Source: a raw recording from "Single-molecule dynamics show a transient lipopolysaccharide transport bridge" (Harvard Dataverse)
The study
The authors label one subunit of the LPS transport machine (LptA, B, C, D or E) in bacteria, inferred to be live Escherichia coli, and follow single molecules. By general knowledge, these proteins carry LPS from the inner to the outer membrane. Some recordings are for tracking motion, others for spot lifetimes; some conditions alter LptC or inhibit LpxC.

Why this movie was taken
It is one of many lifetime recordings, collected to measure how long spots last. Cells are untreated, with no stimulus. Grey is fluorescently labelled LptB, the cytoplasmic ATPase of the inner-membrane complex; tag and dye are unknown. TIRF lights only the cell side next to the coverslip; cell outlines are not shown. Single panel, 150 frames 0.50 s apart (0 to 74.8 s), the start of a 200 s recording. It is a spot-rich 30.7 µm crop, 0.080 µm per pixel, smoothed and background-subtracted with fixed contrast; bright spots saturate. There is no drift or bleach correction. Spots may also vanish by bleaching, blinking or leaving the lit zone; some may be dye on the glass.

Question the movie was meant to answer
How long do individual LptB spots stay visible in place, and do they move, appear or disappear?

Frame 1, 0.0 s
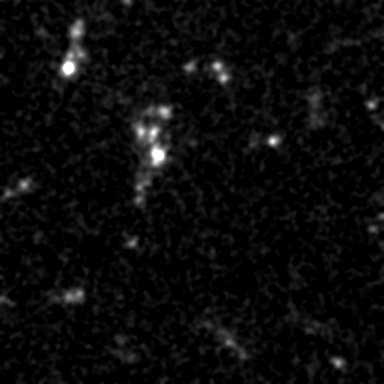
In these bacteria, inferred to be live E. coli, LptB powers the export of newly made LPS. From other work, two LptB subunits sit under LptF and LptG on the cytoplasmic face of the inner membrane, and their ATP binding and hydrolysis drive LPS out of that membrane. LPS passes to LptC, along a periplasmic bridge of LptA, and into the outer membrane through LptD and LptE. A complex joined to this bridge should be nearly immobile, because outer-membrane proteins barely diffuse; an unbridged complex should wander in the inner membrane, and any free LptB would move too fast to form a sharp spot. Spot lifetimes therefore probe how long LptB stays held in place, with dye bleaching setting an upper limit.

At the start, labelled LptB forms compact spots, several grouped in elongated patches a few micrometres long, as expected of rod-shaped cells. The largest group spans about 7 µm, so probably more than one cell. Fainter haze between spots and in a rod-like streak elsewhere may be mobile or out-of-focus LptB. The two saturated spots could hold several molecules, and isolated ones could be dye on the glass. One frame cannot yet show which LptB is anchored.

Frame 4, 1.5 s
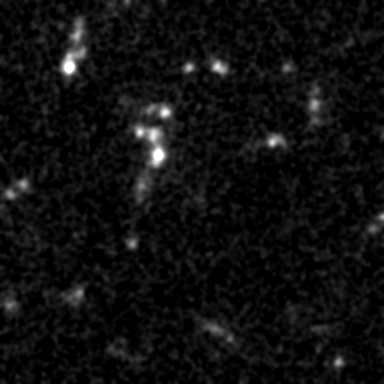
LptB already seems to fall into two populations: one held in place and one wandering. Over 1.5 s the two saturated spots, most of the compact spots in the largest group, and several isolated ones stay put within the resolution of the image. That fits complexes held by a bridge to the outer membrane, although dye stuck to the glass would look the same and the interval is far too short for a lifetime.

Other LptB moves. In one close pair, a molecule closes from about 1 µm to 0.6 µm from its partner, probably by diffusing in the inner membrane. Faint signal appears on alternate sides of a steady spot, and the rod-like streaks and the tail of the largest group redistribute between frames, supporting mobile LptB confined within cells. One spot fades within a second and another appears elsewhere; release or capture, blinking, or movement through the lit zone could each explain this, as could bleaching for the loss.

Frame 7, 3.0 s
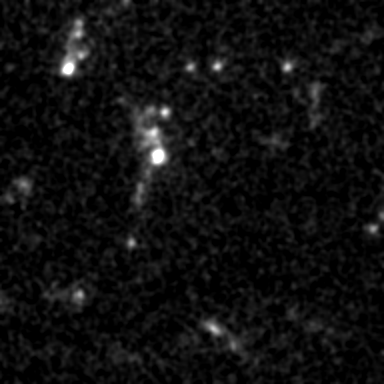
The held LptB population begins to turn over while most of its spots stay put. A bright, compact spot disappears within one 0.5 s step, leaving only faint haze about 3 µm long, roughly a cell length. The haze lay beside the spot before the loss and does not brighten when the spot goes; signal along the cell falls by about half. Bleaching, or escape from the lit zone, therefore fits better than a molecule released to roam the inner membrane beside the glass. In the largest group, one spot lasts to 2.0 s, then blurs into its surroundings over the next second. An isolated spot with no cell-like haze keeps its brightness to 2.5 s and is gone by 3.0 s; one step like this suits a single dye bleaching, blinking or leaving the glass.

The two saturated spots and several others persist in place, now for 3 s. Meanwhile, signal in the rod-like streaks shifts along their length: one gathers transiently near an end and then spreads, while another brightens toward one end. This probably reflects LptB diffusing within the cell, possibly with brief pauses.

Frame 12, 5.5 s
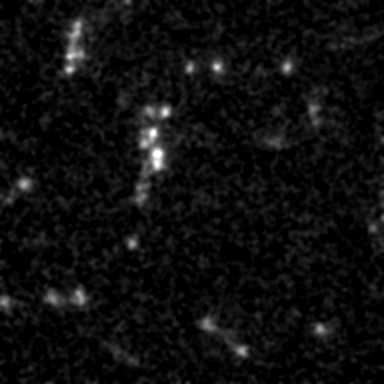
The brightest held LptB breaks down in steps, which supports the earlier suggestion that saturated spots contain several molecules. Both stay very bright until 4.0 s, then lose much of their signal by 4.5 s. The one in the largest group leaves a smaller spot, and by 5.5 s a second spot lies about 0.8 µm away along the cell. Partial loss fits one or more dyes bleaching, or molecules escaping while others stay held. The second spot could be a neighbour unmasked by the loss, or newly arrived LptB.

Several dimmer spots, including three isolated ones, remain in place for 5.5 s, still too short to separate bridge-bound LptB from dye on glass.

Mobile LptB keeps exploring its cells: one rod's signal forms two spots, blurs, then concentrates near both ends about 3.5 µm apart. Elsewhere, a spot emerges from haze by 3.5 s and shifts by roughly 0.6 µm, probably slow diffusion rather than firm capture. Another gathers beside a steady spot, but its hold is unproven.

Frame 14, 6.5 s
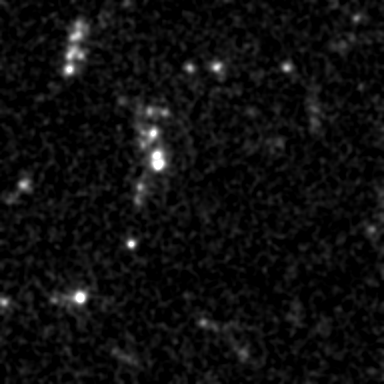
LptB now both settles and disperses within about a second. In one pair about 2 µm apart, plausibly in one cell, a diffuse patch sharpens over two frames into a compact, saturated spot while its partner fades to a faint remnant. Mobile LptB slowing to a stop there would do this, perhaps as a complex joins a bridge, but partner loss alone does not prove transfer, and a dye recovering from a dark state could brighten similarly.

In the largest group, the spot beside the former brightest site keeps gaining signal until it saturates. Simple unmasking, suggested earlier, does not explain this; arrival or dye recovery fits better. An isolated spot also brightens without moving, so brightening alone does not show capture.

The opposite happens elsewhere: one compact spot smears into a short streak by 6.0 s and leaves only faint haze by 6.5 s, favouring renewed diffusion over bleaching in place. Three steady isolated spots persist.

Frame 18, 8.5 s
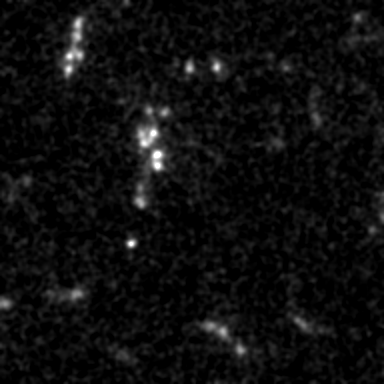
LptB now mostly shows short-lived stops. The compact, saturated spot that sharpened around 6.5 s spreads by 7.0 s into a dimmer, short streak along the cell and does not re-form by 8.5 s. Its brief stay weakens the idea of stable bridge joining; it was probably a transient pause, or several mobile molecules coinciding. Signal elsewhere in the cell does not rise as the spot dims, so bleaching or escape from the lit zone also contributes.

In two rods, LptB alternates between a smooth streak and a spot from frame to frame. One gathers near one end at 7.5 s, then about 2.6 µm away at 8.0 s. That is probably too far for one inner-membrane complex in 0.5 s, so several molecules, or freely diffusing cytoplasmic LptB that briefly pauses, are more likely.

In contrast, the neighbouring bright pair in the largest group keeps its positions for these 2 s, so the later spot looks held. Two other holds end. A spot in place since the start drops to faint haze in one step at 7.0 s, and an isolated one falls to a faint, flickering remnant in place; both fit bleaching or blinking. Three isolated spots persist.

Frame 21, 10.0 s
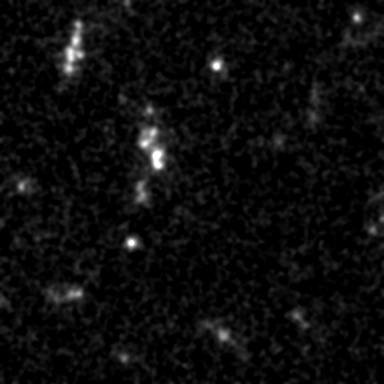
Two long-held LptB spots now end without visible motion. In the largest group, a spot present since the start weakens around 6 s and is lost in one step at 9.0 s; two levels suggest two dyes going dark in turn. One isolated spot, also present since the start, is gone by 9.5 s, with no streak or haze spreading from it. Bleaching is a likely cause of both, since release would look the same only if the molecule escaped fast. The isolated spot's neighbour about 2 µm away holds its position and brightens, and another isolated spot also persists. Such long stays could still be bridge-bound LptB or dye on glass.

In the largest group, the bright pair remains for another 1.5 s, supporting the view that both are held. Extra signal fills the gap between them by 9.5 s, perhaps from another LptB molecule arriving.

Mobile LptB keeps redistributing: the spot at that group's tail blurs into faint patches, and one rod's scattered signal collects near its middle, then dims. Elsewhere, haze condenses into a compact spot by 10.0 s, too recently to call it capture.

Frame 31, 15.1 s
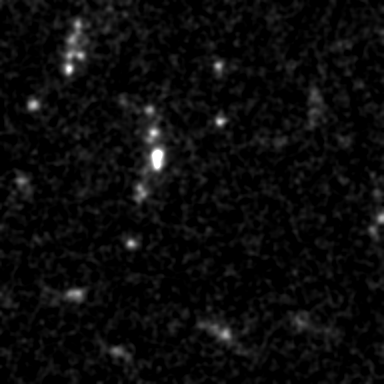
Held LptB is now losing signal at several sites while their positions stay fixed. One bright isolated spot stays saturated to 12.0 s, apart from a dim frame at 10.5 s, is much dimmer by 12.6 s, and then persists in place. This fits several dyes sharing a site with some bleaching, though the brief dip shows that blinking contributes and escape of one molecule would look the same. A second isolated spot still persists but is dimmer by 15.1 s. A third, first seen around 6.5 s, is lost in one step at 13.1 s.

In the largest group, the bright pair has now held for about 9 s, and two dimmer neighbours have stayed put since the start. A spot beside one of them fades between 10.0 and 14.6 s, so stays differ within one group.

New spots also appear: one by 11.5 s lasts in place to 15.1 s, and another is clear only at 15.1 s. With no rod-like haze around them, dye landing on glass or recovering from a dark state is as plausible as captured LptB.

Mobile LptB still makes brief stops: one streak gathers a spot at its end around 13.6–14.1 s, which spreads again by 15.1 s.

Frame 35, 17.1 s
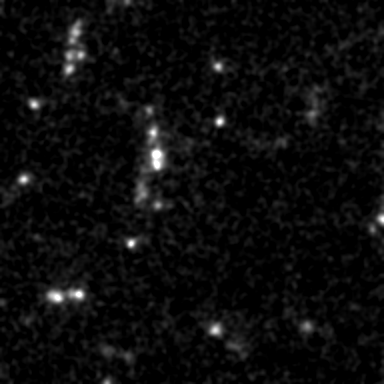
Mobile LptB now makes several brief stops. In one streak, probably a single cell, a blurred patch sharpens by 16.6 s into two saturated spots about 0.7 µm apart. By 17.1 s they are about 1.7 µm apart, one barely displaced, the other shifted by roughly 1 µm if it is the same molecule. So at least two LptB molecules probably share this membrane, and neither has proved a lasting hold. A second rod stays a smooth streak from 15.6 to 16.6 s, then condenses into one compact spot by 17.1 s, too recently to call capture.

Beside the largest group's tail, a spot appears at 16.1 s and takes two steps of about 0.8 µm, the second partly doubling back. That fits random diffusion of an inner-membrane complex, although different molecules could appear in turn.

The bright pair stays in place, now for about 11 s, as do four isolated spots, so held and mobile signals coexist; dye on glass remains possible for the isolated ones.

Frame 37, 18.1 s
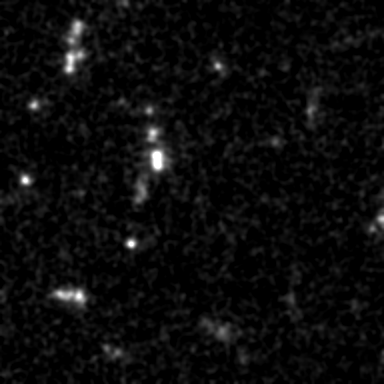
The stops made by mobile LptB around 17.1 s prove brief. The spot that had just condensed in one rod smears by 17.6 s into a streak about 4 µm long, roughly a cell length, and by 18.1 s only a dim patch remains. Signal spreading along the cell favours resumed diffusion over bleaching alone, so this was probably a pause rather than bridge joining. In the other rod, the two separated spots dim into about three, then blur into a nearly continuous streak, consistent with several LptB molecules moving within one cell. The wandering spot beside the largest group's tail is gone by 17.6 s, so its path cannot be followed further.

By contrast, one bright isolated spot vanishes within a single 0.5 s step, leaving almost nothing nearby; bleaching or blinking is likely, though fast escape would look similar. The bright pair holds for about 12 s while the gap between its spots fills, perhaps with another LptB. Four isolated spots persist.

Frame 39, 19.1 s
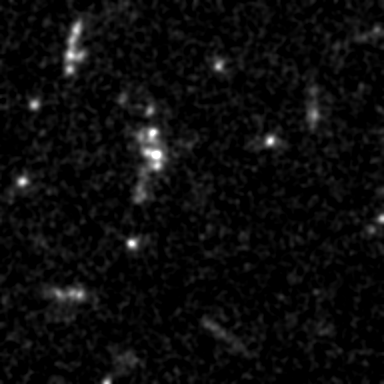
LptB that filled the gap between the largest group's bright pair has gone by 18.6 s, resolving the pair again, now held for about 13 s. The filler was probably a brief visitor, since extra signal appears on the pair's side and persists to 19.1 s. The lower spot of the pair is dimmer, which fits partial bleaching or loss of that visitor.

Elsewhere, faint haze condenses in one 0.5 s step into a compact spot that stays to 19.1 s. This could be mobile LptB slowing to a stop, though dye recovery or landing on glass remains possible. In one rod, a patch spreads into a smooth, faint streak 4–5 µm long, consistent with fast diffusion along a cell.

Of the four persistent isolated spots, one blurs and shifts by about 0.25 µm while its neighbours barely move. Drift cannot explain this, so that molecule is probably not rigidly stuck to glass, unless another replaced it.

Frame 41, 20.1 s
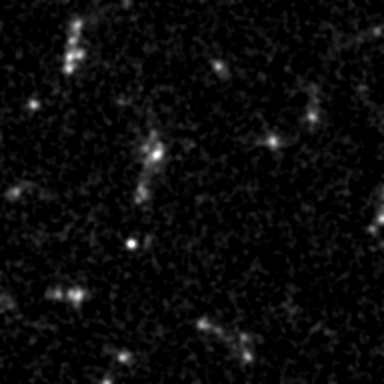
Held LptB in the largest group now lets go or goes dark at several sites. The lower spot of the long-lived pair fades by 19.6 s and is gone by 20.1 s, ending a stay of about 14 s, while its partner persists but dims. Two other spots further along, both in place since the first frame, also vanish in one step between 19.6 and 20.1 s, after about 20 s. The group loses almost half its signal and its haze does not brighten, so the molecules did not simply resume diffusing beside the glass. Near-simultaneous losses could be chance bleaching or escape from the lit zone; a slight focus change is less likely because a nearby isolated spot stays sharp and bright.

Release is better supported elsewhere: an isolated compact spot smears by 19.6 s and partly re-forms by 20.1 s, about 1 µm away. A molecule resuming slow inner-membrane diffusion fits better than bleaching in place.

Mobile LptB settles in the opposite direction. The smooth streak gathers into spots near both ends, about 4.4 µm apart, so probably at least two molecules, and another diffuse patch condenses into a compact spot. Neither has yet shown a lasting hold.

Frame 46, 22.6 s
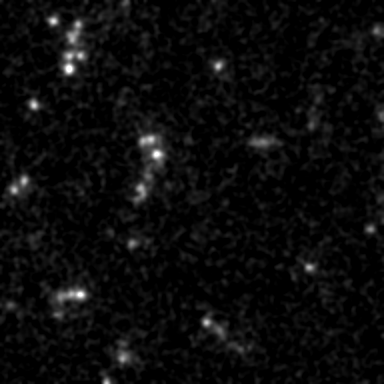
A held LptB site now goes dark and recovers, so loss of signal is not always release or permanent bleaching. One bright isolated spot falls to a faint remnant at 20.6 s, returns in the same place by 21.1 s, saturates at 21.6 s, then falls to about half its former level by 22.6 s. Dye blinking, with one of two dyes then lost, fits best, though repeated movement out of the lit zone or binding by successive molecules could look similar; a lifetime ended at 20.6 s would be too short.

Elsewhere, a compact spot holds until 21.6 s, dims, then spreads into a streak about 2.5 µm long by 22.6 s. The spot loses about two-thirds of its signal while the rest of the cell gains nearly as much, so LptB has spread along the membrane rather than bleached; this is good evidence of resumed diffusion. The two end-of-cell gatherings seen at 20.1 s also blur; only one later sharpens again, so neither was a firm hold.

Conversely, another streak resolves by 21.6 s into two spots about 1 µm apart that stay put for 1 s, perhaps mobile LptB pausing. A new spot appears at 21.1 s and persists in place, but capture is unproven.

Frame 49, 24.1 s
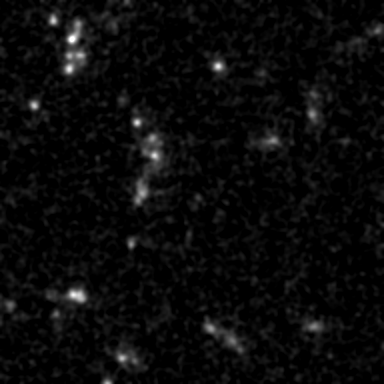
LptB pauses keep ending within a second or two, while mobile molecules gather and stop elsewhere. A pair about 1 µm apart, probably the one that settled at 21.6 s, loses one spot by 23.1 s, leaving only haze around the other, and both are gone by 23.6 s. Brief diffusive stops that ended would do this, though double bleaching or blinking is possible.

In one rod, signal strung along about 2 µm collapses by 23.1 s into one saturated spot, holds at 23.6 s, then widens into two overlapping spots by 24.1 s. Several LptB molecules converging and separating fits better than a single stable capture. Beside another group, a faint streak appears at 23.6 s and is replaced by a compact spot at 24.1 s, perhaps a mobile molecule slowing.

One isolated spot vanishes in a single step without spreading, so bleaching or blinking is likely. A compact cluster and several isolated spots keep their positions, although the cluster's relative brightness shifts.

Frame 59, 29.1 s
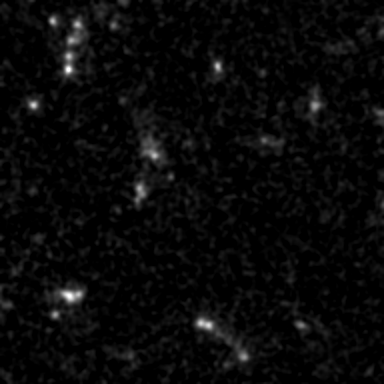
LptB keeps its two behaviours, and the clearest ending is abrupt: the isolated spot that blinked around 20.6 s, in place since the first frame, weakens at 28.6 s and is gone by 29.1 s without leaving a streak. After nearly 29 s at one spot, bleaching or blinking is more likely than release into slow diffusion, and it may never have been more than dye on the glass.

Mobile LptB still stops only briefly. One cell's signal condenses into a spot at 25.1 s, in the same place as its earlier holds, fades, then goes from streak to spot to streak between 27.6 and 29.1 s. In another rod, LptB spreads into a faint, smooth streak for about 2 s, then gathers at both ends, about 4 µm apart, with two spots at one end. At least three molecules probably share that cell.

The converging pair seen at 24.1 s resolves to about 1 µm apart, merges into one saturated spot by 27.6 s, and widens again by 29.1 s. This looks like repeated local encounters or blinking, not one fixed complex.

The compact cluster loses a side spot at 26.1 s, steady since the start, but its main sites and three isolated spots hold for these 5 s.

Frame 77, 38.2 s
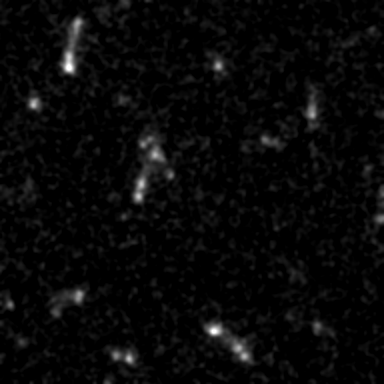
LptB at several sites stays put for most of these 9 s while mobile LptB beside it repeatedly gathers and spreads. The compact cluster keeps its end spot throughout and its other sites until about 36.6 s. By 38.2 s those sites merge into a smooth streak about 4 µm long. Mobile LptB passing along one cell would mask held spots, but release is also possible. General defocus is unlikely, since close spots elsewhere remain resolved. Two isolated spots persist, though one dims; the spot beside the cluster is gone by 30.6 s.

In the long rod, LptB's bright end spot disperses into a faint streak by 33.6 s. A new compact spot forms by 34.6 s about 0.9 µm further inward and keeps its position to 38.2 s, while streaks and spots come and go along the rest of the cell. A stay of 3.6 s amid mobile molecules of the same cell suggests LptB is being held there. The other rod's converging pair again spreads, forms a saturated spot at 36.6 s and dims.

One isolated spot, seen only at 35.1 s without cell-like haze, may be briefly attached dye, blinking, or short-lived LptB capture.

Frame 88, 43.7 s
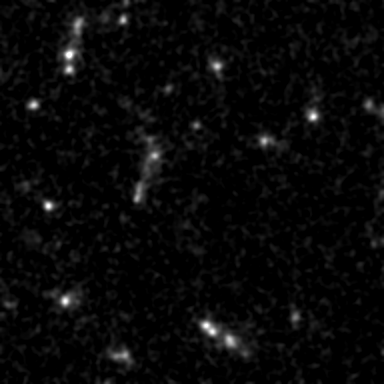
Some LptB now looks genuinely captured within cells. In one rod, a blurred streak sharpens by 38.7 s into a compact spot that stays in place to 43.7 s, while faint haze remains along the cell beside it. In the long rod, the spot that settled at 34.6 s also keeps its place, now for about 9 s, as other LptB moves past it along the cell. Such stays fit a membrane complex joining a bridge better than a brief diffusive pause, and the surrounding mobile LptB makes dye on glass less likely. The first rod's haze does not fall as its spot appears, however, so a dye recovering or a molecule arriving from the unlit side is also possible.

In another cell, LptB spreads, splits and blurs until 41.7 s, then collapses by 42.2 s into one saturated spot that dims in place by 43.7 s, still too brief to call held. The 4 µm streak resolves again into an end spot and a neighbour about 1.1 µm away, so mobile LptB probably masked the end site rather than it having been lost.

Elsewhere, a spot lasts from 39.2 to 41.7 s, then vanishes; a dimmer one about 1.5 µm away at 43.7 s may be the same molecule after release. A bright isolated spot appears only at 43.7 s, origin unknown. Two long-lived isolated spots persist.

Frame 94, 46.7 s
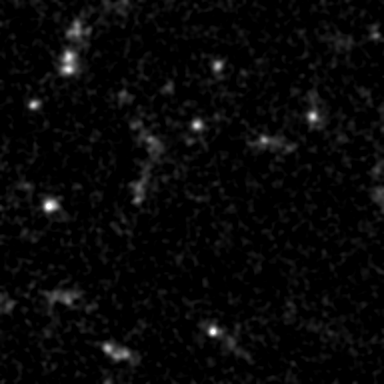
A hold on LptB ends within one cell. A saturated spot with haze beside it stays in place until 45.7 s, falls to a faint remnant by 46.2 s, and leaves only a dim streak about 3 µm long by 46.7 s. The haze was already there and does not brighten as the spot goes, so bleaching of a held dye, or its escape from the lit zone, fits better than release into the lit membrane.

In the long rod, LptB's held site persists for these 3 s, now for about 12 s in all; a second spot about 0.7 µm away is a brief visitor, lost by 44.2 s. Another site about 1.8 µm along strengthens, then is nearly lost by 46.7 s. Elsewhere, a diffuse patch resolves by 44.7 s into two spots about 1.5 µm apart that last 2 s, perhaps slowed LptB, but capture is unproven.

In the largest group, the last signal at its brightest site, occupied since the first frame, fades at 45.7 s and is gone by 46.2 s, after about 45 s. The cluster's close pair keeps its positions while the brighter signal switches to its end spot. One isolated spot flickers repeatedly in place, favouring blinking over repeated release. Two long-lived isolated spots persist.

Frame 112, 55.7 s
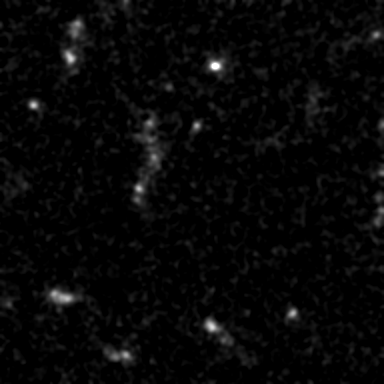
LptB's holds now end in contrasting ways. In one rod, a compact spot in place since 38.7 s drops in one step after 48.2 s, leaving a dim streak along the cell, about 3 µm long by 51.2 s. The streak is no brighter than the haze already there, so bleaching or escape from the lit zone fits better than release. In the long rod, LptB stays at one site until 55.2 s, about 20 s in all, while other signal comes and goes up to 3 µm away; by 55.7 s it shifts about 0.5 µm along the cell without a matching loss of signal. This favours release of a held molecule into the membrane.

Away from clear cell haze, a bright spot stays in place until 54.7 s and is gone by 55.7 s with no streak, so bleaching or blinking is likely. In the cluster, the end site, occupied since the start, is nearly lost in one step after 50.2 s while its neighbour 1.1 µm away persists. One of the two spots that settled at 44.7 s lasts to 53.2 s.

The tail of the largest group gathers a spot from about 52 s that keeps its place.

One long-lived isolated spot roughly doubles in brightness at 55.2 s, perhaps from a second dye.

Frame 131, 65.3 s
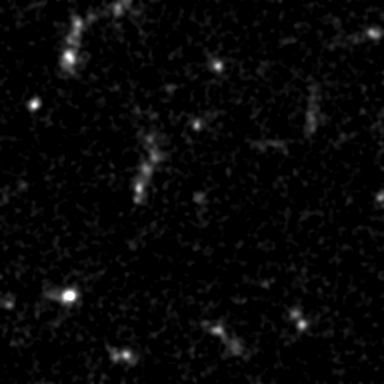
LptB now shows another clear within-cell hold. In one cell, an elongated patch about 2 µm long collapses by 57.2 s into a compact spot that stays in place to 65.3 s, while mobile signal and haze persist on one side. At least 8 s without displacement fits a complex joined to a bridge better than a diffusive pause, although successive molecules at one site are possible. In the largest group, the tail spot also keeps its position throughout, now for about 13 s, while a second spot stands out only around 60 s.

The long rod, which held LptB for about 20 s, shows no new lasting hold: its signal forms two spots near the former site at 57.2 s, spreads by 58.7 s, then re-forms only briefly, favouring renewed diffusion.

The isolated spot that brightened at 55.2 s falls by about half by 59.7 s, back to its former level, and stays there, supporting the second-dye idea. A brief focus change may have blurred it, but a neighbour recovers and it does not. Another isolated spot vanishes by 60.2 s, then returns with a companion about 1 µm away, so blinking and a new arrival are both plausible.

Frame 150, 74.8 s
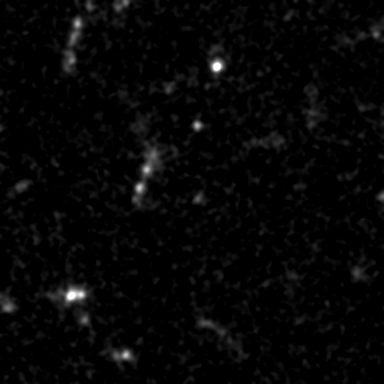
LptB's within-cell hold that began at 57.2 s now lasts about 17 s, and the molecule may have gained company. Its saturated spot, haze still beside it, stays almost in place through 74.8 s; it broadens at 73.3 s, then resolves into that spot and a dimmer one about 0.75 µm away. A second LptB arriving fits, rather than the held one moving. Another spot nearby lasts from 68.8 to 74.8 s.

In the lower part of the largest group, two LptB sites about 1.5 µm apart also hold for all 9.5 s, one of them since about 52 s. Both outlast most pauses seen earlier, supporting bridge-bound complexes, and because the excerpt ends first these stays are minimum lifetimes.

Other holds end differently. In the compact cluster, a bright site occupied almost throughout the movie elongates by 68.3 s and is only haze by 71.8 s, fitting release or partial bleaching; the cluster's far end brightens meanwhile, so capture of a released molecule is possible. A bright isolated spot, in place since 11.5 s, vanishes after 70.3 s without a streak. A stay of 59 s that ends in one step suits a dye bleaching, perhaps on the glass, better than LptB release. Mobile LptB forms two spots in one rod at 70.3 s, then spreads into a faint 5 µm streak.

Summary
LptB is the ATPase that powers LPS export. From other work, it works with LptF and LptG in the inner membrane and should be nearly immobile when joined through LptC and LptA to the outer membrane, where proteins do not diffuse (PMC11912417). Here LptB showed both behaviours from the first seconds. Mobile LptB spread into streaks 3–5 µm long, gathered into spots and usually dispersed within 1–2 s (6.5–8.5, 17.1–18.1 s). Held LptB kept its position for longer: two sites in the largest group for about 20 s from the start, one in the long rod for about 20 s (34.6–55.2 s), and one in another cell for about 17 s, from 57.2 s to the end. A few spots spread or shifted along the cell with little loss of signal, which suggests release (21.6–22.6, 55.2–55.7 s). More often a spot vanished in place, or fell in steps, without the surrounding haze brightening (20.1, 46.2, 48.7 s), fitting bleaching, blinking or escape from the lit zone. By 74.8 s the upper sites of the largest group had faded to haze, probably in part from bleaching. No treatment was applied, and held and mobile LptB coexisted to the end.

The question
The movie answers this partly. LptB spots do move, appear and disappear. Many last 0.5–2 s; others stay in place within cells for about 9.5 s (38.7–48.2 s), 14 s (to 19.6 s), 20 s (34.6–55.2 s) or at least 17 s (57.2–74.8 s), the last cut off by the end of the excerpt. Some cluster sites stay occupied for 45–70 s, perhaps by successive molecules, and one isolated spot lasted 59 s. Movement is clear where streaks and spots interchange (17.1–18.1 s); the spreading at 22.6 s best supports release, because the cell gained about what the spot lost. The movie gives no reliable binding lifetime: a spot went dark and returned at 20.6–21.6 s, bleaching is uncorrected, successive molecules may share a site, and isolated spots may be dye on glass. It cannot show that held LptB is bridge-bound.

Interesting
1. One cell's LptB stops repeatedly within about 0.2 µm of the same place (0–1.5, 18.6–21.6 and 24.6–25.1 s). A bridge or an island of outer-membrane LptD, which forms clusters (PMC11912417), may recapture LptB there. Confidence is low to moderate, since that part of the cell may simply lie closer to the glass. Two-colour imaging with LptD, and a map of illumination along each cell, would test this.

2. Mobile LptB blurs along most of a cell within one frame (19.1, 74.8 s), yet other molecules seem to step only about 0.8 µm (16.1–17.1 s). The short steps suit a model inner-membrane protein, which diffuses at 0.05–0.4 µm² per second (PMC4276291); the blur may reflect a faster, perhaps cytoplasmic, state. Confidence is low, because several molecules can overlap. Sparser labelling, frames of 10–20 ms and comparison with LptF would help.

3. One isolated site stays occupied for all 75 s, and its brightness doubles at 55.2 s, halves by 59.7 s and rises again at the end. It could be dye on glass that blinks or an unusually durable site with exchanging LptB. Confidence is low. Cell outlines, unlabelled control cells and bleaching followed by recovery would separate these.

